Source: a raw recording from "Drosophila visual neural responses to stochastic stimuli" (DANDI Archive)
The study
The authors image neurons of the motion-detection circuit in the optic lobe of living fruit flies during visual stimulation. They alter ion channel expression in single cell types to ask how the timing of inputs to the direction-selective T4 (light-edge) and T5 (dark-edge) cells sets speed tuning. Tm3 is an excitatory input to T4.

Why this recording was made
It is one of many. Its label, T4T5_GC6f_Tm3, suggests a genetic control: Tm3 driver, no manipulation. The fly is female. T4 and T5 express GCaMP6f, which brightens as calcium rises; two-photon excitation is at 930 nm. Left: fluorescence, fixed contrast. Right: dF/F against each pixel's 25th percentile in this clip, from -55.3% (black) to +396.3% (white), dim pixels damped. The clip covers 0 to 59.69 s, the first 780 of 12762 raw frames, 4 averaged per frame (about 0.31 s), assuming 13 Hz; a series header says 3 Hz. Frames are smoothed and apparently already motion-corrected, so jumps and black margins can be artefacts; stripes or uniform flicker are probably stray stimulus light. Scale, orientation and the stimulus shown are not recorded; no structures are labelled.

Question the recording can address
Where and when does calcium-reporter fluorescence change in T4 and T5 cells of a control fly during this minute, if at all?

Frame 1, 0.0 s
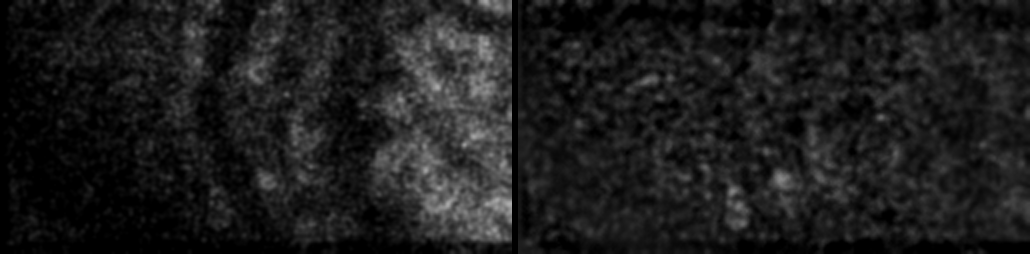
T4 and T5 cells turn local light changes into direction-selective signals. In flies generally, T4 dendrites sample medulla layer 10, where Mi1 and Tm3 supply most of the synapses and are probably excitatory [PMC5435463], while T5 dendrites sample the lobula. Each cell compares signals from neighbouring points in visual space, so the relative timing of its inputs helps set the speeds it prefers. T4 answers brightness increments and T5 decrements, and the axons of both end in the four lobula plate layers, one per cardinal direction [PMC5582866]. This fly probably carries the Tm3 driver without a channel manipulation, so it should show normal T4/T5 activity; GCaMP6f here reports calcium in T4 and T5, not in Tm3 itself.

At the start, most of the labelled neurites are near their resting calcium level. GCaMP6f outlines three thin curved bands beside a broader, lumpy, brighter mass: a near band next to the mass, a middle band and an outer band, with fine fibres beyond. The bands are probably layered axon terminals, and the mass may be packed cell bodies or another neuropil. The mass is bright but nearly flat in dF/F, so its brightness reflects reporter and tissue density more than activity. Two or three patches in the bands stand modestly above baseline, but the frame carries correction margins, so displaced tissue is as likely as active terminals.

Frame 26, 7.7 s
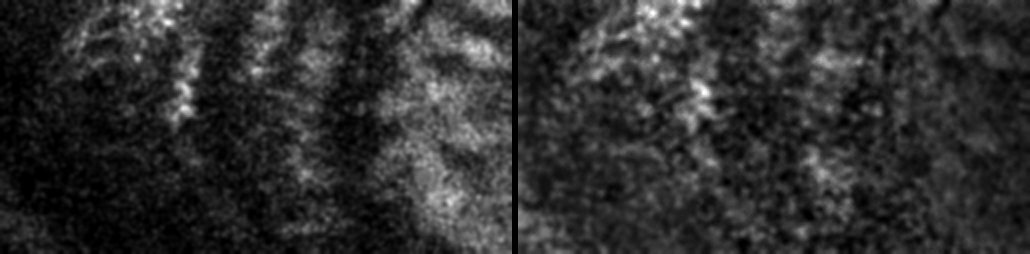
T4/T5 neurites show two calcium responses separated by several quiet seconds, as expected of cells driven only when a suitable stimulus crosses their receptive fields. The start of the middle band brightens within the first second, peaks at 1.2-1.8 s at about twice its resting signal and fades by about 4.5 s. A thin fibre joining it to the outer band lights with it at 0.9-1.8 s, so both may belong to the same active branch.

From about 4.5 to 7 s the bands stay close to rest apart from a weak patch in the middle band. Then the outer band, the fine fibres beyond it and the near band rise together from 7.4 s and are strong by 7.7 s. Over unlabelled tissue, an even background steps up at 7.1-7.7 s. It is probably stray light from a brightening display, which would make this an ON response, the kind that T4 carries. Brightening across a wide area could drive several bands at once, and terminals in different lobula plate layers would share it if each layer saw a component of its preferred motion. The mass keeps its texture and position closely enough that displacement cannot explain the rise.

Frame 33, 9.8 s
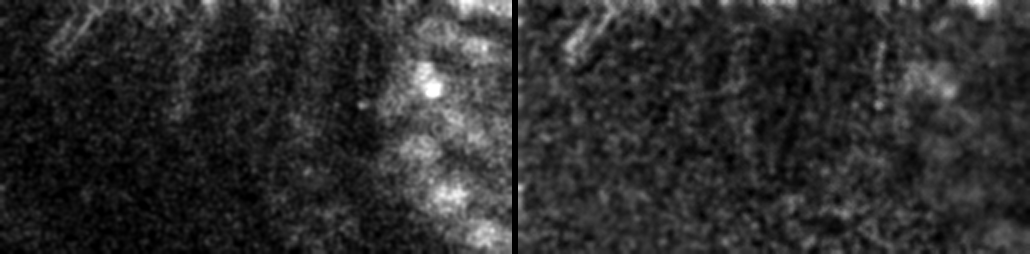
T4/T5 neurites in the outer and near bands carry the same response, but the near band holds it longer. The outer cluster is strongest at 7.7-8.6 s and mostly gone by 9.2 s. The near band rises from 7.4 s along much of its length, then its strongest sites shift farther along by 8.6-9.2 s and fade by about 10 s. The background light stays raised, so the terminals answer the change in brightness rather than its level; falls over about a second are plausible for calcium clearance and GCaMP6f decay. The paired fibres beyond the outer band rise and fall with the terminals, so they are probably active neurites.

In the mass, two compact bodies brighten strongly between 7.7 and 9.8 s, the upper one to about twice its resting signal, and a third appears at its edge. If the mass is cell body rind, these are probably somata whose calcium rises about a second after their neighbours' terminals. Most of the mass gains some signal and little of it loses any, while its texture between the bodies persists, which fits calcium better than one focal plane replacing another; a small shift also occurs.

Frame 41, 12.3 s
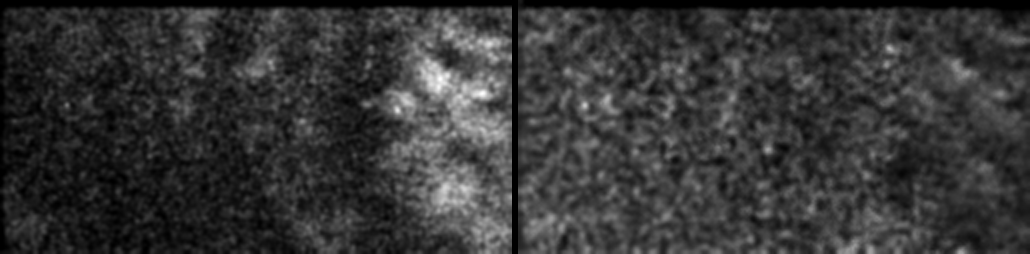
T4/T5 terminals in neighbouring bands show a brief calcium rise at the far end of the outer and middle bands, reaching into the adjoining end of the near band. It begins where the bands leave the field at 10.8 s, peaks at 11.1 s, reaches a little farther in along the middle band by 11.4 s and is gone by 12.0 s. The background light climbs meanwhile, so brightening is probably sweeping across the fly's view and has now reached receptive fields mapped to this end. If the bands are lobula plate layers, which share a retinotopic map, one local edge could drive cells with different direction preferences together; inward spread over two or three frames is too short to prove a direction.

The two bright bodies in the mass do not rise with this burst: the upper one slowly dims from its 9-10 s peak and the lower one has partly recovered towards rest, a slower course than that of the terminals. The paired fibres have faded by 10.8 s, with the earlier response. The tissue shifts vertically from 11.1 s, leaving a margin, but that displacement is small beside the separation of these patches from the earlier ones.

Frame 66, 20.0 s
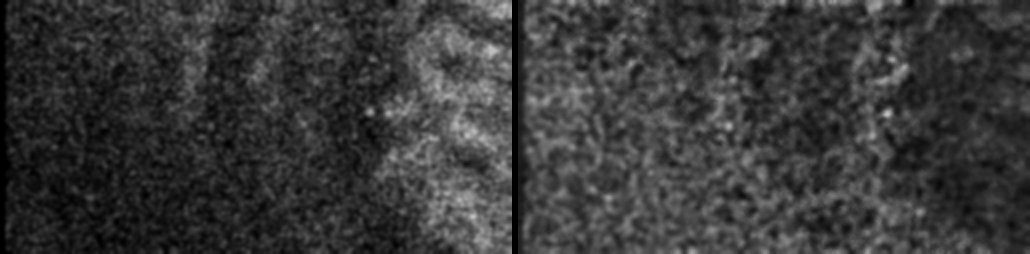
T4/T5 neurites give one more brief local calcium rise, then stay close to rest for about five seconds. A compact site in the near band lights at 12.9 s, peaks at 13.2-13.8 s at more than three times its baseline and fades by about 15 s, with a weaker patch farther along the band. It starts just as the background light makes its last jump, at about 12.5 s, so the last stage of brightening may have driven it. The background then holds a steady high plateau to 20.0 s and no comparable cluster appears. T4 and T5 report moving changes in brightness, so silence under steady light is what they should show.

The mass also returns to rest: its bright bodies fade after 13-14 s, leaving a mesh around dark gaps that closely matches its texture before the response. Decay of calcium in cell bodies fits this return better than a lasting depth shift. If these are cell bodies, the gaps could be nuclei that exclude GCaMP6f. The weak dF/F streaks along the mass's edge and between bands are not activity either: the added light is even, so it raises the ratio most where tissue is dimmest.

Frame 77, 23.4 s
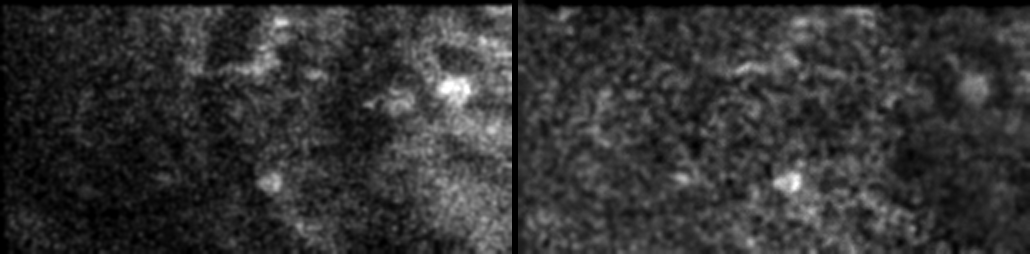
T4/T5 neurites leave the quiet state as the background light starts to fall, from about 21.2 s. The start of the middle band brightens from 21.5 s, and the fibre joining it to the outer band strengthens again, clearest at 22.8-23.4 s. This same pair lit together at 0.9-1.8 s, so an active branch now explains the fibre better than a neurite that happens to enter focus. If the stray light follows the display, dimming would favour the OFF-responsive T5 cells, although the reporter does not separate them from T4.

At 22.8-23.1 s the far ends of the outer and middle bands flare, and at 23.4 s a compact cluster stands out farther in along the middle band. Calcium is thus appearing at successive places from the far end inward, as an edge crossing neighbouring receptive fields could produce. Its decay has yet to be seen, and a correction margin shows some vertical movement.

Within the mass, a round body beside the one that lit at 8-12 s brightens between 22.2 and 22.8 s and stays bright while the surrounding mesh largely keeps its form. It is probably another cell body with raised calcium, though movement is not fully excluded.

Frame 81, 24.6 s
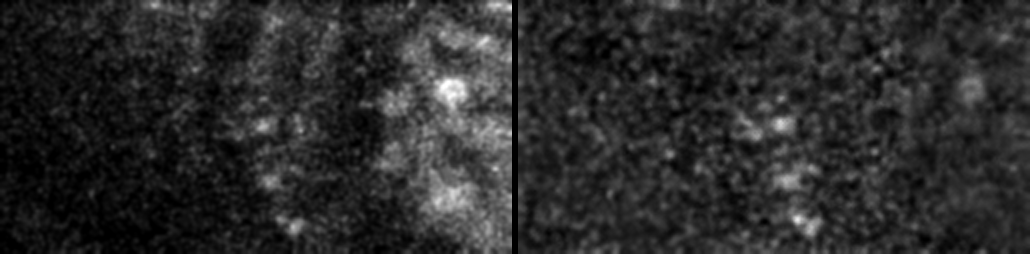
T4/T5 terminals along the middle band now light in order from the far end toward the middle. The site seen at 23.4 s is followed by one farther in at 23.7 s, which peaks at 24.0 s at nearly five times its baseline, with weaker patches in the neighbouring bands. The onsets run one way along most of the band within about a second of the flare at 23.1 s. Earlier sites do not switch off as later ones start: by 24.6 s three patches remain along the band, including one near the 23.4 s site. The response is therefore a travelling onset followed by activity that outlasts it. If the bands are retinotopic lobula plate layers, a dark edge moving over neighbouring receptive fields is the simplest cause, since the background light is falling throughout.

The crossing fibre is lost by 24.0 s, together with the signal at the start of the middle band, as expected of an active branch whose drive has passed. The mass's round body stays bright with little loss and at 24.6 s hints at a darker centre, making a soma with its nucleus more plausible. A second body lower in the mass starts to brighten, later than the terminals.

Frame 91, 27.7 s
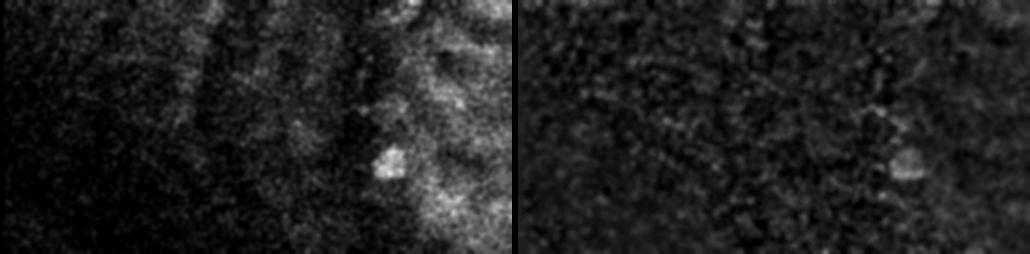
T4/T5 terminals in the middle band sustain their calcium signal for about two seconds after the sweep, then fall quiet. Two sites, one at mid-band and one farther along, stay bright from 24.6 to 25.5 s, with weaker beads between them, probably neighbouring terminals. By 26.2 s little remains and by 27.1 s the band is near baseline. The background light reaches its floor at about 26 s, so the loss coincides with the end of the dimming, as expected of terminals driven by falling light.

A thin neurite beside the outer band appears at 25.2 s, peaks at 25.5 s and is gone by 26.8 s, and the stretch of outer band it leads to brightens at 25.5-26.2 s. Rising together, they look like one active neurite and its terminal, though a fibre crossing focus remains possible. In the mass, the earlier round body fades slowly while a separate body at the edge brightens steadily from about 24.5 s and holds. The texture around it is preserved, so slow calcium in a cell body is likelier than a new plane; without a calcium-insensitive label, entry into focus cannot be ruled out.

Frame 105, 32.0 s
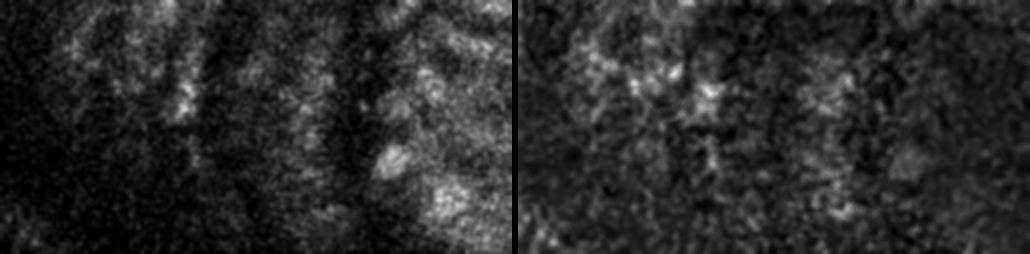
T4/T5 terminals stay near resting calcium for almost four seconds while the background light holds its floor, then several bands activate within about 0.6 s. From 27.7 to 31.4 s only one small spot rises, at the same near-band site as at 12.9-14.5 s, weakly around 29.5-30.8 s. It flickers under steady light, so one spontaneously active terminal is possible. The background steps up at 31.4-31.7 s, and by 32.0 s clusters stand out in the outer band, in the fibres beyond it and in the near band. These are the places that lit at 7.7 s after the previous step, about 24 s earlier. A repeated stimulus driving the same terminals explains this far better than chance movement, and brightening makes an ON response, so T4, the likelier source.

The mass rises little so far, which argues against a general brightness change, although its lower body is starting to brighten. The edge body stayed bright through the quiet period and dims slightly at 32.0 s. It was dark during the equally quiet seconds before 7 s, so it is not simply a fixed bright soma; either its calcium outlasts the dimming response or it has moved into focus.

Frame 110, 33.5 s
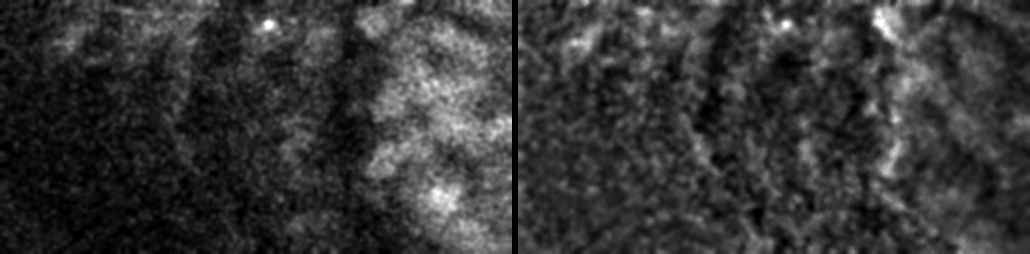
T4/T5 terminals in several bands stay active for about another second before calcium largely subsides. The active sites change: the fibres beyond the outer band are strongest at 32.3-32.6 s, while the near band brightens along much of its length and then contracts by 33.2 s to a ring-like cluster at its start. The outer band's first cluster weakens by 32.3 s, and a spot farther along it is clear at 32.9-33.2 s. Staggered drive to different receptive fields could explain this better than one synchronous flash. As after the earlier brightening step, the response fades while the background stays raised, so it follows the change in light rather than its level.

By 33.5 s most band signal has faded as the tissue slips sideways. The mass's edge forms a narrow dF/F rim while its round body loses its separate outline, and this rim is probably labelled tissue displaced into the formerly dark gap. A compact spot newly bright at the start of the middle band may be an active terminal, its spread not yet seen. In the mass, the lower body and then a central one brighten after the terminals, as cell bodies did after the first step.

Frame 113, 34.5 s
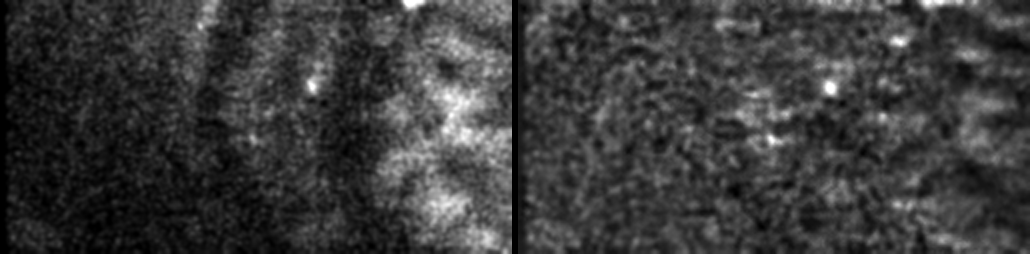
T4/T5 terminals in the middle band begin to light in sequence, starting from the end opposite the one where the 23.1 s sweep began. The spot at the band's start at 33.5 s is followed by sites progressively farther along at 33.8, 34.2 and 34.5 s. The background light climbs meanwhile, so a bright edge crossing neighbouring receptive fields is a plausible cause. The step between sites is much larger than the tissue's own displacement, so the sequence is not merely movement.

The tissue does shift: at 33.8 s the mass's dF/F rim breaks up and dark gaps reopen, supporting displaced tissue as the rim's cause. A very bright body enters at the margin of view in the same frame and persists to 34.5 s, probably a strongly labelled cell or fibre carried in. A smaller body beside the mass briefly shows a ring around a dark centre, as expected of a cell body whose nucleus excludes GCaMP6f. A central body in the mass has roughly doubled since the quiet period, so some of the change there is probably calcium. At 34.5 s the compact near-band site seen at 12.9-14.5 s flares again.

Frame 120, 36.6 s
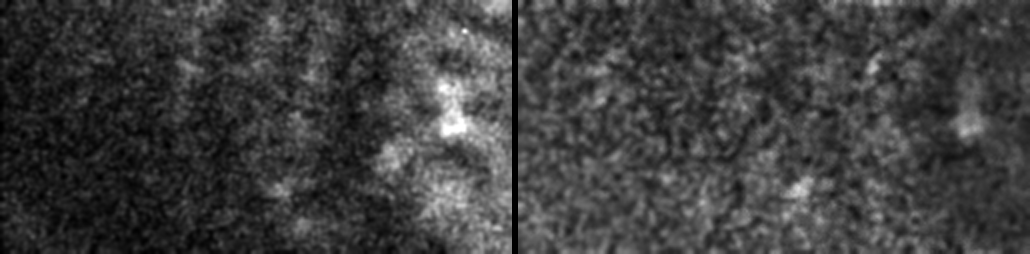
T4/T5 terminals complete a sweep along the middle band from its start to its far end. Having begun at 33.5 s, the brightest site moves past mid-band by 34.8 s, farther along at 35.1 s and to the far end at 35.4-35.7 s, and most has faded by 36.3 s. The sequence runs opposite to the one at 23.1-24.0 s, and the mass does not move with it, so it is not a bulk shift. If the bands are retinotopic lobula plate layers, a bright edge was probably crossing neighbouring receptive fields the other way. One site near the far end relights weakly at 36.6 s.

The near-band site seen at 34.5 s stays bright through 36.3 s. It has lit and gone dark several times, which favours an active varicosity over a fixed bright structure, although movement also affects so small a spot. In the mass, two touching bodies have been bright since about 34 s and form one elongated spot by 36.6 s. One of them did not brighten comparably during the first brightening, so different cells may be driven by different edge directions; their steadiness after the terminals fade fits slow somatic calcium.

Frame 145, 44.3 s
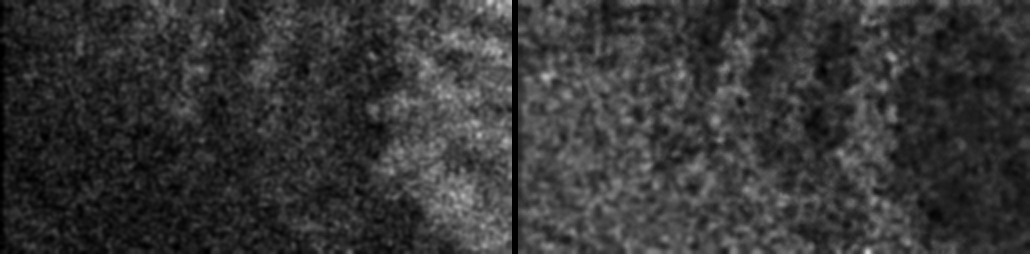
T4/T5 terminals return to near-resting calcium and show no strong local cluster through 44.3 s. The background light makes its last jump at about 36.5 s and then holds the same high plateau as at 13-21 s. This second silence under steady light supports the view that these cells answer changing rather than constant brightness. The weak middle-band patch at 36.6 s lasts to about 37 s. The near-band site stays up to 38.2 s, with a thin fibre along the same band at 37.8 s that could be a brief response or a neurite crossing focus.

The mass relaxes more slowly. Its two central bodies dim from about 38 s and merge into the surrounding mesh by 41-42 s, and the edge body fades over a similar period, while the texture between them changes little. A gradual fall over several seconds fits calcium declining in cell bodies after the response; a slow focus drift is possible but is not needed. Weak dF/F streaks return along the mass's edge and between the bands, as at 14.8-20.0 s, because the even added light again raises the ratio most where tissue is dim.

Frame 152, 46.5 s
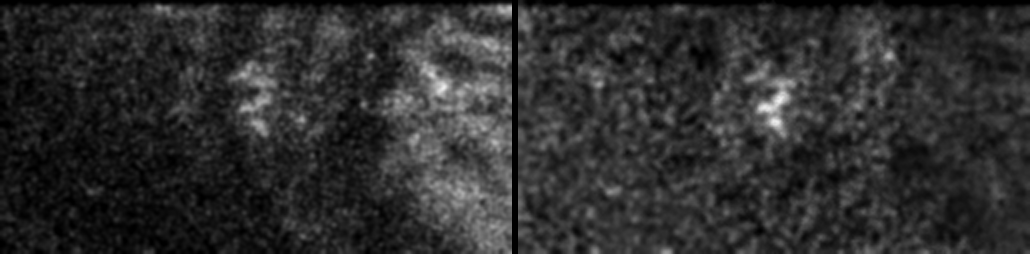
A group of T4/T5 neurites in the middle band leaves the quiet state as the background light falls, from about 45 s. A weak patch near the band's start appears at 45.8 s; the brightest signal lies farther along at 46.2 s and becomes a jagged row of bright spots by 46.5 s, probably neighbouring terminals or branches. The stepwise rise over about 0.7 s fits calcium building up in successive cells as their receptive fields are driven. Dimming also preceded the middle-band response at 21.5-24 s, about 24 s ago, which favours an OFF response and hence T5. This time it starts near the band's other end, so the edge may be moving the opposite way; decay is still unseen.

The broad dF/F streaks weaken over the same interval because the added light is fading, not because tissue has moved back. In the mass, a bright spot appears at 46.2 s at the place of the upper body that lit at 8-12 s, and persists. A correction margin at 46.5 s means movement may have sharpened the cluster, but the much weaker change in the mass makes calcium its likelier main cause.

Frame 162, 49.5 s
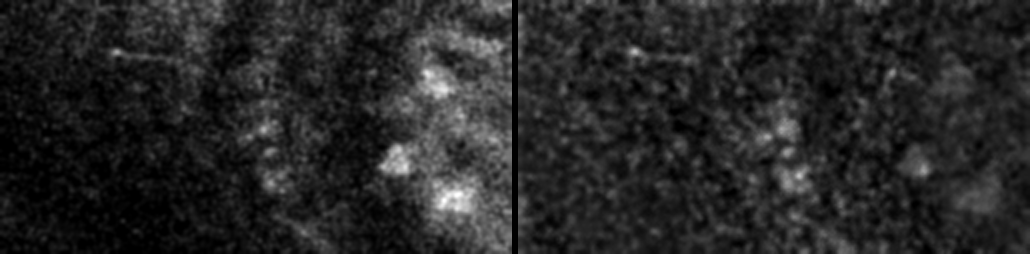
T4/T5 terminals carry the 46.5 s response along the middle band to its far end, then hold it there and at two earlier sites. The mid-band peak at 46.8 s is the strongest in the band during this clip, at about six times its baseline. By 47.4 s the brightest signal lies well beyond it and by 47.7 s at the edge of view. The onsets run in one order along the band, opposite to those during the previous dimming at 23.1-24.0 s. A dark edge crossing neighbouring receptive fields in the reverse direction is a plausible cause. Two sites that stayed on after that earlier sweep are bright again at 48.6-49.5 s, a repeatable after-response rather than a new edge.

Three compact bodies brighten in and beside the mass from about 46 to 49 s, later and more slowly than the terminals, and hold position, so sideways drift explains the sweep poorly. They lie at places that lit before, and the edge body's ring-like look at 48.0 s suggests a soma with a dark nucleus; calcium in somata fits this. The thin fibre beside the outer band returns at 48.9 s, where it appeared at 25.2 s in the same phase of dimming, so it is probably an active neurite.

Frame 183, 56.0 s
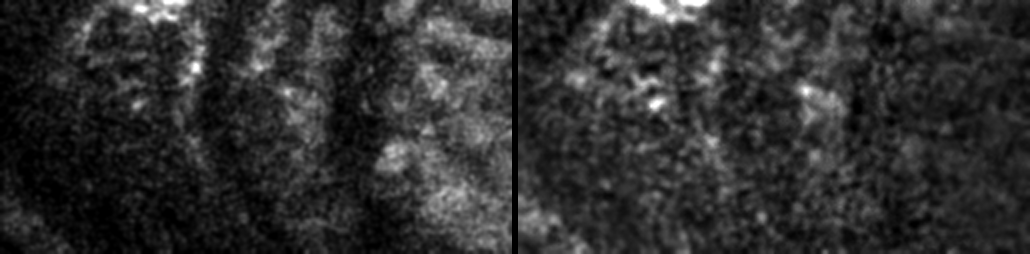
T4/T5 terminals stay mostly quiet for several seconds, then several bands rise by 56.0 s. The middle-band sites are almost gone by 50.8 s as the background light reaches its floor, ending the earlier response, and the thin fibre beside the outer band fades by about 51 s. From 51.4 to 55.1 s the compact near-band site is bright again under steady darkness, much as at 29.5-30.8 s, so it is probably one varicosity with raised calcium, perhaps spontaneous. The edge body stays bright with a rim at 50.5 s, strengthening its reading as a soma; it held on through the previous dark period too.

The background steps up at 55.7 s. The start of the middle band brightens in the same frame, and by 56.0 s the outer band, the near band and a mesh of fibres beyond the outer band are bright, with a very bright patch at the edge of view. The same regions lit after the brightening steps at 7.4 and 31.7 s, so this is a third ON response to a recurring stimulus rather than newly exposed neurites. The mass stays nearly flat, so calcium in the terminals explains the rise.

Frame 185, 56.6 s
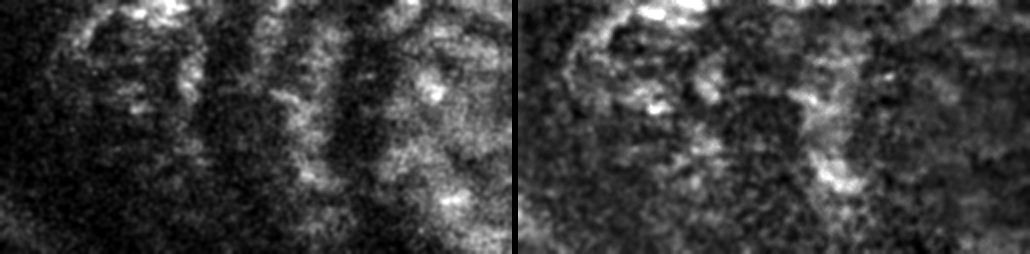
T4/T5 terminals sustain and extend the ON response seen at 56.0 s. In the near band, the signal starts as a compact patch and fills much of the band by 56.3 s. By 56.6 s it is strongest in a curved cluster farther along, while the first stretch has dimmed somewhat. The near band showed a similar shift toward its far part at 8.0-9.2 s. A bright edge reaching successive receptive fields could cause this, but broad activation at 56.3 s also fits wide-field drive with unequal local decay.

The mass keeps its form through 56.3 s, so the first step is mainly calcium in terminals. By 56.6 s two bright bodies stand out in the mass at the places that lit at 8-10 s, about a second after the terminals began. That repeat of both place and lag fits calcium in the same cell bodies better than a chance plane shift. The edge body dims and its outline softens, so it does not follow its neighbours. The bright patch and mesh beyond the outer band persist, and the curved fibre there strengthens as it did in the two earlier ON responses, so these are probably active neurites.

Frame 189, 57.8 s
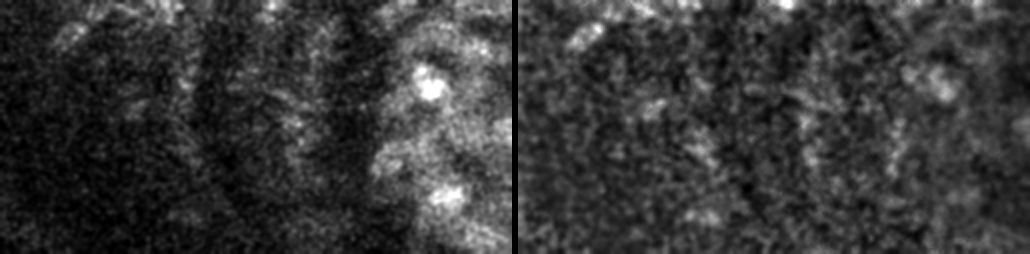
T4/T5 terminals lose much of the calcium signal that began at 55.7 s, although it takes over two seconds to subside. In the near band, the curved cluster breaks into separate spots by 56.9 s, a few sites along its inner edge stay strong at 57.2 s, and a weaker signal still remains at 57.8 s. The outer band's spots and the mesh beyond it fade over the same period, so shared calcium activity probably contributed there, with clearance and GCaMP6f decay following once drive lapsed. A short branch entering the near band outlasts its neighbours until 57.2 s, perhaps through unequal drive.

The bodies in the mass move the other way, reaching their peak as the bands dim. Three of them brighten where bodies brightened at 8.5-10 s, 48 s earlier, and the pattern of gain across the mass matches closely, whereas it matches the 33.8-36 s pattern only weakly. Recurring somatic calcium, slower than that of the terminals, explains this well; brain movement that repeats with the stimulus is the remaining alternative. The straight paired fibres beyond the outer band, clear from 56.6 s, also match those at 8.0-9.8 s, so they are likelier to be active than exchanged.

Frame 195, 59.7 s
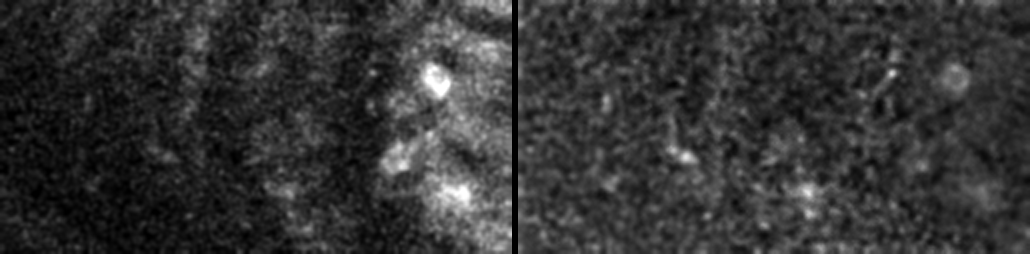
T4/T5 terminals in the outer and middle bands begin a final response after a brief lull. The patches left from the ON response fade by 58.8 s. At 59.1 s two diffuse clusters rise together at the far ends of these bands; by 59.4 s each has a compact bright spot nearer the bands' middle, and by 59.7 s both are weaker. The same far-end burst followed the first brightening step at 10.8-11.4 s, after the same delay of about 3.4 s, so it is probably a later stage of the same stimulus, such as an edge reaching these receptive fields. Near-simultaneous drive in two bands fits retinotopically matched lobula plate layers, and the inward step fits an edge moving on. Full decay lies beyond the clip.

The bright bodies in the mass stay raised through the burst, as they did at 11 s. A vertical shift at 58.8-59.4 s disturbs the mass's dF/F, but the two clusters are far larger than it could produce. The upper body becomes a ring around a dark centre by 59.7 s, as expected of a soma cut through its nucleus. A thin fibre newly visible beside the mass may be a focus change.

